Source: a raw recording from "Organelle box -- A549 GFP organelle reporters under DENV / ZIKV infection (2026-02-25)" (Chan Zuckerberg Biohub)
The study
Live A549 human lung adenocarcinoma cells, each well carrying one GFP-tagged organelle marker (EDC4, MAP1LC3B, NCLN, ATP1B3 or GOLGA2), were imaged in 3D every 6 h on a spinning-disk confocal under four conditions: two uninfected wells, Dengue virus and Zika virus.

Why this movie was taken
It is one of 9 fields from the Zika well (D1) with the EDC4 marker; wells A1 and B1 (uninfected) and C1 (Dengue) are the comparisons. The collection records organelle markers over time with and without virus; this field was not chosen for what it shows. Left panel: GFP-tagged EDC4, a P-body marker, as a maximum projection that may not span the whole cell depth (gamma 0.7, fixed contrast; brightest parts can saturate). Right panel: label-free phase, one plane, same field. 0.352 µm per pixel. Only 4 frames, at 0, 6, 12 and 18 h after the first; filming began a few hours after virus was added, dose not given. No channel reports which cells are infected. Cells can move, divide or detach unseen between frames. Bleaching, drift and focus are uncorrected. Fields of one well may overlap and are not independent replicates.

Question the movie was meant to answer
In a Zika-exposed well, do the EDC4-GFP signal and the cells' number, shape or appearance in phase change over 18 h, and if so, in which cells and when?

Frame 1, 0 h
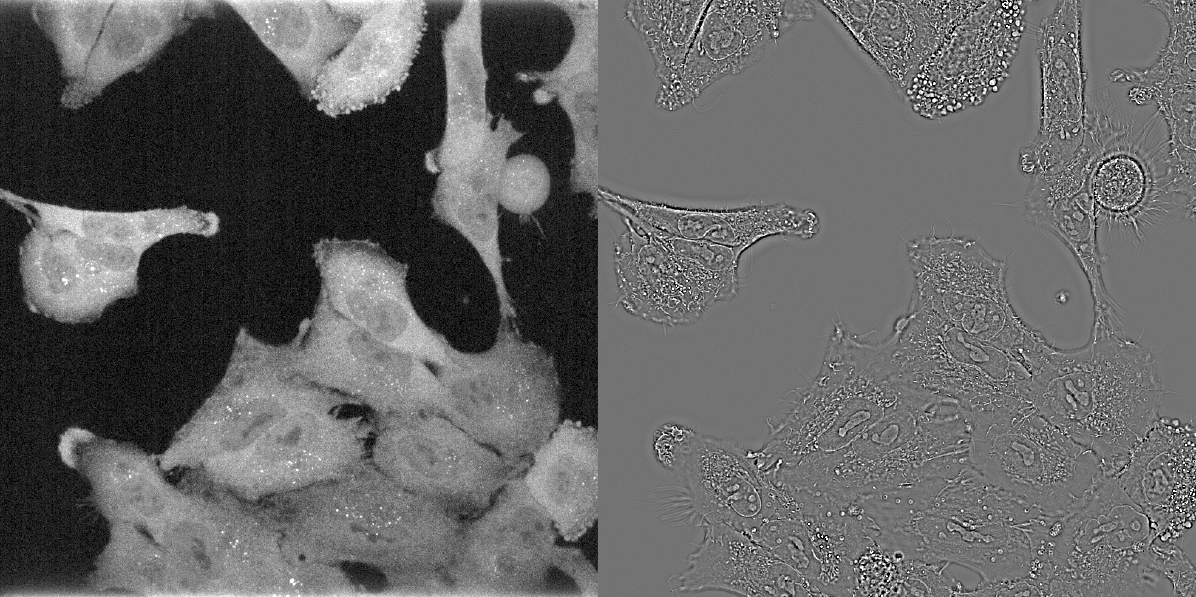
These A549 lung epithelial cells carry GFP on EDC4, a scaffold that helps DCP2 remove the 5′ caps of mRNAs, after which XRN1 can degrade them. EDC4 exchanges between the cytosol and P-bodies, condensates of translationally repressed mRNA and decay proteins. Zika brings a capped RNA genome that is translated and copied at the ER, and other work shows that flavivirus RNA fragments stall XRN1 and that infection can reduce or redistribute P-bodies. The experiment asks whether EDC4 or the cells change as infection could progress.

A few hours after exposure, most cells are still spread and attached, many joined in an epithelial island with ruffled free edges. EDC4 is mostly diffuse in the cytoplasm and weaker in nuclei, with small P-body-like puncta that vary in number between neighbours. One smooth, round cell, ringed by retraction fibres in phase, has only faint puncta; it is probably in mitosis, when P-bodies are known to disassemble, although no chromosomes are resolved and early detachment is possible. Two cells, one at the upper edge of the field and one beside the island, bear many EDC4-containing blebs, suggesting cortical stress or early death. Nothing here shows which cells are infected, so the blebbing cannot be assigned to Zika.

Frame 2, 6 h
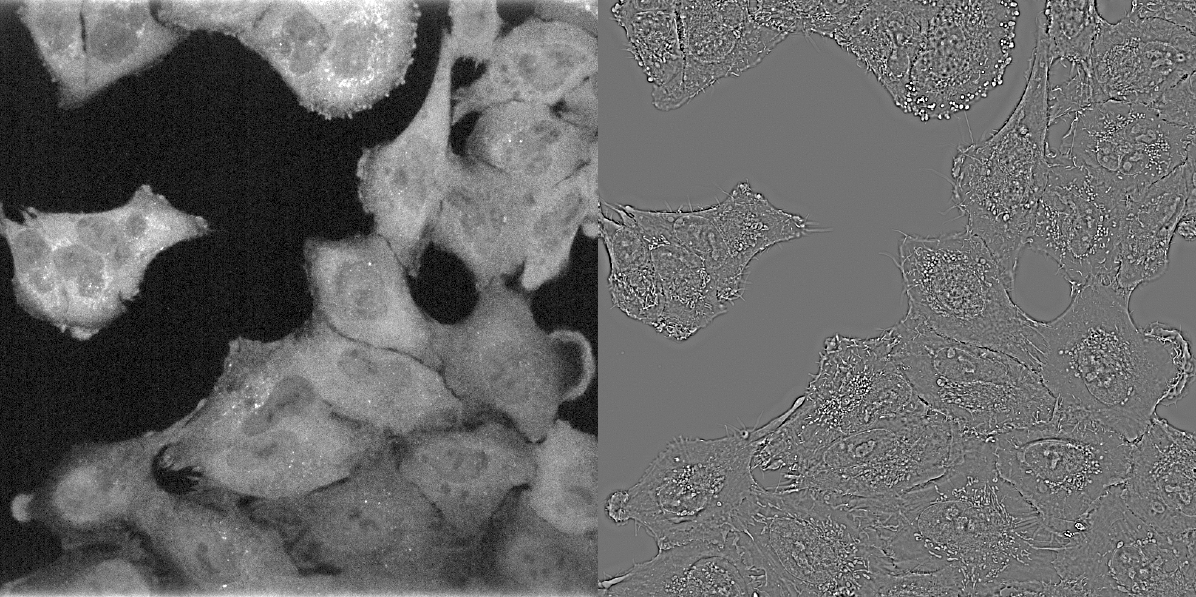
The cells keep migrating and spreading, with no visible wave of death six hours on. The round cell is gone, and flat, attached cells now fill the space around it and reach toward the island. This fits mitotic exit and respreading, as suspected, but neighbours moving in or detachment could look the same at this interval. One island cell extends a thin, curved sheet with an EDC4-rich rim, probably a ruffling lamella.

The blebbed cell at the upper edge remains attached, its protrusions shorter, and the cell where the second blebber lay beside the island now has a smooth margin; both weaken the early-death reading. The upper-edge cell now holds coarse, bright EDC4 patches near its nuclear region, larger than typical P-bodies; these could be stress-related clusters or thick cytoplasm in projection. The isolated group looks slightly patchier around its nuclei but not brighter: its diffuse EDC4 has dimmed a little, as it has across the field.

The island now shows well under half as many fine puncta per cell area, with EDC4 still diffuse. Fields from uninfected wells lose puncta over the same six hours, so this early P-body loss does not need the virus; settling after handling, denser culture, bleaching or focus could each contribute.

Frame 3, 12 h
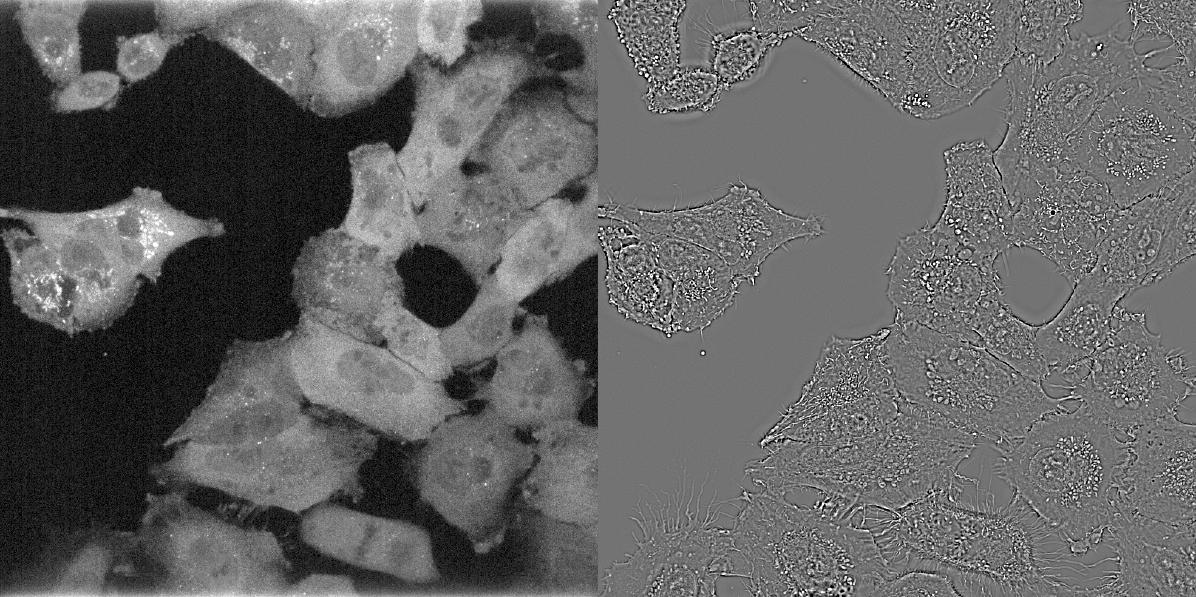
The strongest EDC4 changes are now in a few cells rather than spreading through the field. In the isolated group, coarse EDC4 clusters have brightened and multiplied beside the nuclei, covering about 95 µm² against 20-30 µm² before; the biggest are several µm² across their area, far larger than typical P-bodies. They overlie granules that are bright in phase, so GFP-tagged protein in or on degradative compartments, or the compartments' own autofluorescence, now looks likelier than free mRNA condensates. Stress-related assemblies remain possible, although Zika is known to inhibit stress-granule assembly [PMC5531678]. One cell has dark gaps among the clusters, either vacuoles or a cleft at its junction. Zika is known to vacuolate some cells, but infection status is unknown here.

The upper-edge cell's own patches have faded, and it has lost most of its blebs and remains spread, so early death looks less likely still. Its neighbour and another cell along that edge have gained coarse patches instead. Some island cells around the cell-free gap show distinct fine puncta again, though fewer than at the start.

Lower island cells have pulled apart, leaving retraction fibres, so adhesion and contractility are being remodelled. Among them, a narrow body crossed by a dark seam and fringed with fibres could be two daughters respreading after division. Two small, compact cells near the upper edge could be recent daughters or shrinking cells. No widespread death is visible.

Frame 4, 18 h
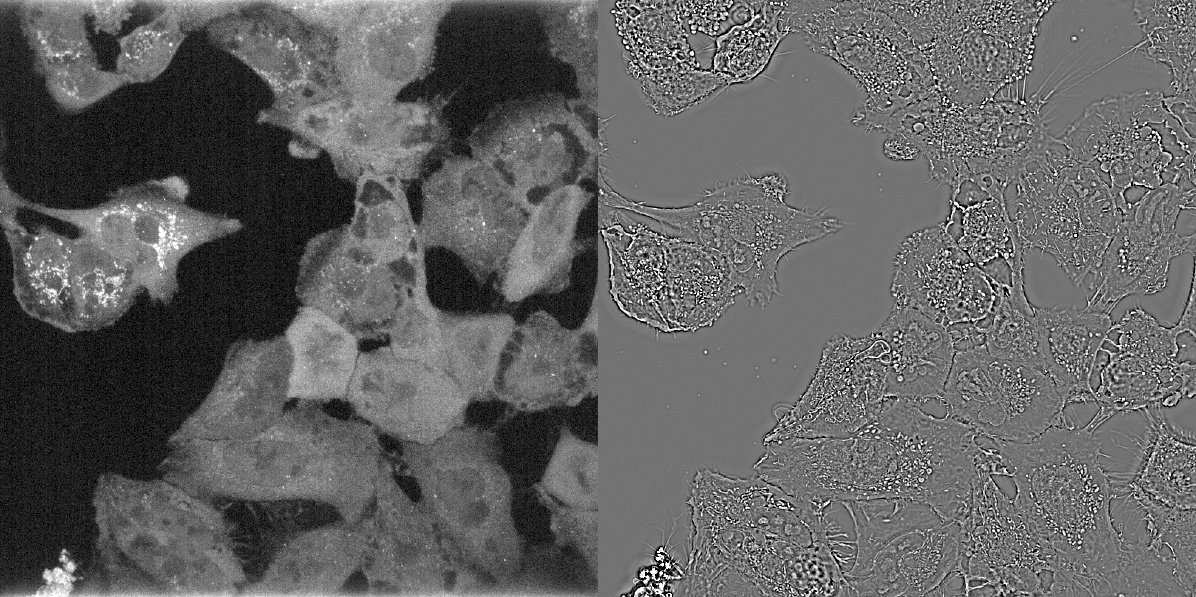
Fluid-like pockets now open in many cells while the strong EDC4 clustering stays confined to a few. In the central, outer and upper island cells, EDC4-poor pockets roughly 8-14 µm long are bounded in phase by sharp, bright rims, some curving round a nucleus and crossed by thin strands. Such rims favour vacuoles or clefts between overlapping cells over merely thin cytoplasm. Zika causes massive vacuolation in several other human cell types [PMC9555206]. Similar rimmed pockets appear in two other fields of this well but not in three uninfected fields, so a virus effect is plausible, though infection is unmarked and the wells are few.

In the isolated group, coarse clusters now crowd around the nuclei of neighbouring cells, covering about 165 µm² and holding roughly a sixth of the group's measured EDC4 signal while the diffuse pool dims. They still overlie phase-bright granules, fitting degradative compartments better than ordinary P-bodies. Most island cells keep diffuse EDC4 with fine puncta, arguing against complete P-body loss.

The two compact cells near the upper edge appear to have spread, one with coarse puncta, so shrinkage toward death now looks unlikely if these are the same cells. The island is being remodelled: the central gap has narrowed beside a taut strand of cytoplasm, with only a thin cell foot separating it from open space, and retraction fibres span a new opening above. A bright, granular clump at the lower edge is probably a dead cell or its debris, perhaps drifted in.

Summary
EDC4 is a scaffold of the mRNA-decapping machinery that moves between the cytosol and P-bodies. Its distribution can therefore change when a cell alters mRNA translation or decay, as flavivirus infection is known to do in other work. At 0 h, EDC4 was mostly diffuse with fine puncta, though puncta number already varied between cells, and two cells blebbed. By 6 h, coarse patches had appeared in the upper-edge cell, the isolated group was only slightly patchier, and island cells had lost more than half their fine puncta per cell area; uninfected fields lost puncta too. At 12 h, the isolated group's clusters covered about three times the area seen at 6 h and overlay phase-bright granules, the upper-edge cell's patches had faded while cells near it gained some, and fine puncta had partly returned. By 18 h, clusters crowded the nuclei of the isolated group, and many cells contained EDC4-poor pockets with sharp phase rims. Meanwhile the round cell was replaced by flat cells by 6 h, probably after mitosis, and the epithelium migrated, opened gaps and narrowed others. Most cells stayed attached.

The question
Partly. EDC4 changed strongly in a minority of cells: coarse clusters were obvious at 12 h and most extensive at 18 h in the isolated group, and came and went in upper-edge cells. Diffuse EDC4 dimmed by about a quarter across the island, as in uninfected fields, so bleaching is a sufficient explanation. Fine puncta fell early and partly returned; they were not lost across the field. In phase, cells spread, moved and separated, blebbing subsided, rimmed pockets became widespread by 18 h, and probable debris appeared without widespread death. Cells crossed the field's edges and were not counted, so a change in number is unresolved. The pockets are the best candidate for a Zika effect: two other fields of this well show them and three uninfected fields do not. Coarse EDC4 clusters are not specific, since one uninfected field also has cells with them. Infection status remains unknown, so cause is not shown.

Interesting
1. Coarse EDC4 clusters grew in neighbouring cells of the isolated group, from about 20 µm² in total at 0 h to about 165 µm² at 18 h, over phase-bright granules. They could be GFP-tagged protein or autofluorescence in degradative compartments, local infection, or shared ancestry with high GFP expression. The growth is clear; its cause is not. Stain for Zika envelope or NS3, DCP1A, G3BP1 and LAMP1, and compare with untagged EDC4 and unlabelled cells.

2. The upper-edge cell lost most of its blebs by 12 h while remaining spread, and its EDC4 patches, prominent at 6 h, faded with them. This suggests reversible cortical stress or recovery from rounding rather than death. I am moderately sure it is the same cell. Imaging every few minutes with membrane, actin and caspase reporters would test this.

3. EDC4-poor pockets about 8-14 µm long, rimmed in phase, were widespread by 18 h. They could be vacuoles, which Zika causes in several human cell types [PMC9555206], or clefts where cells overlap. That they are real structures is clear; that they are vacuoles, or viral, is moderately likely. Examine full z-stacks with membrane and ER markers, alongside viral staining, and score all uninfected and Zika fields blind.

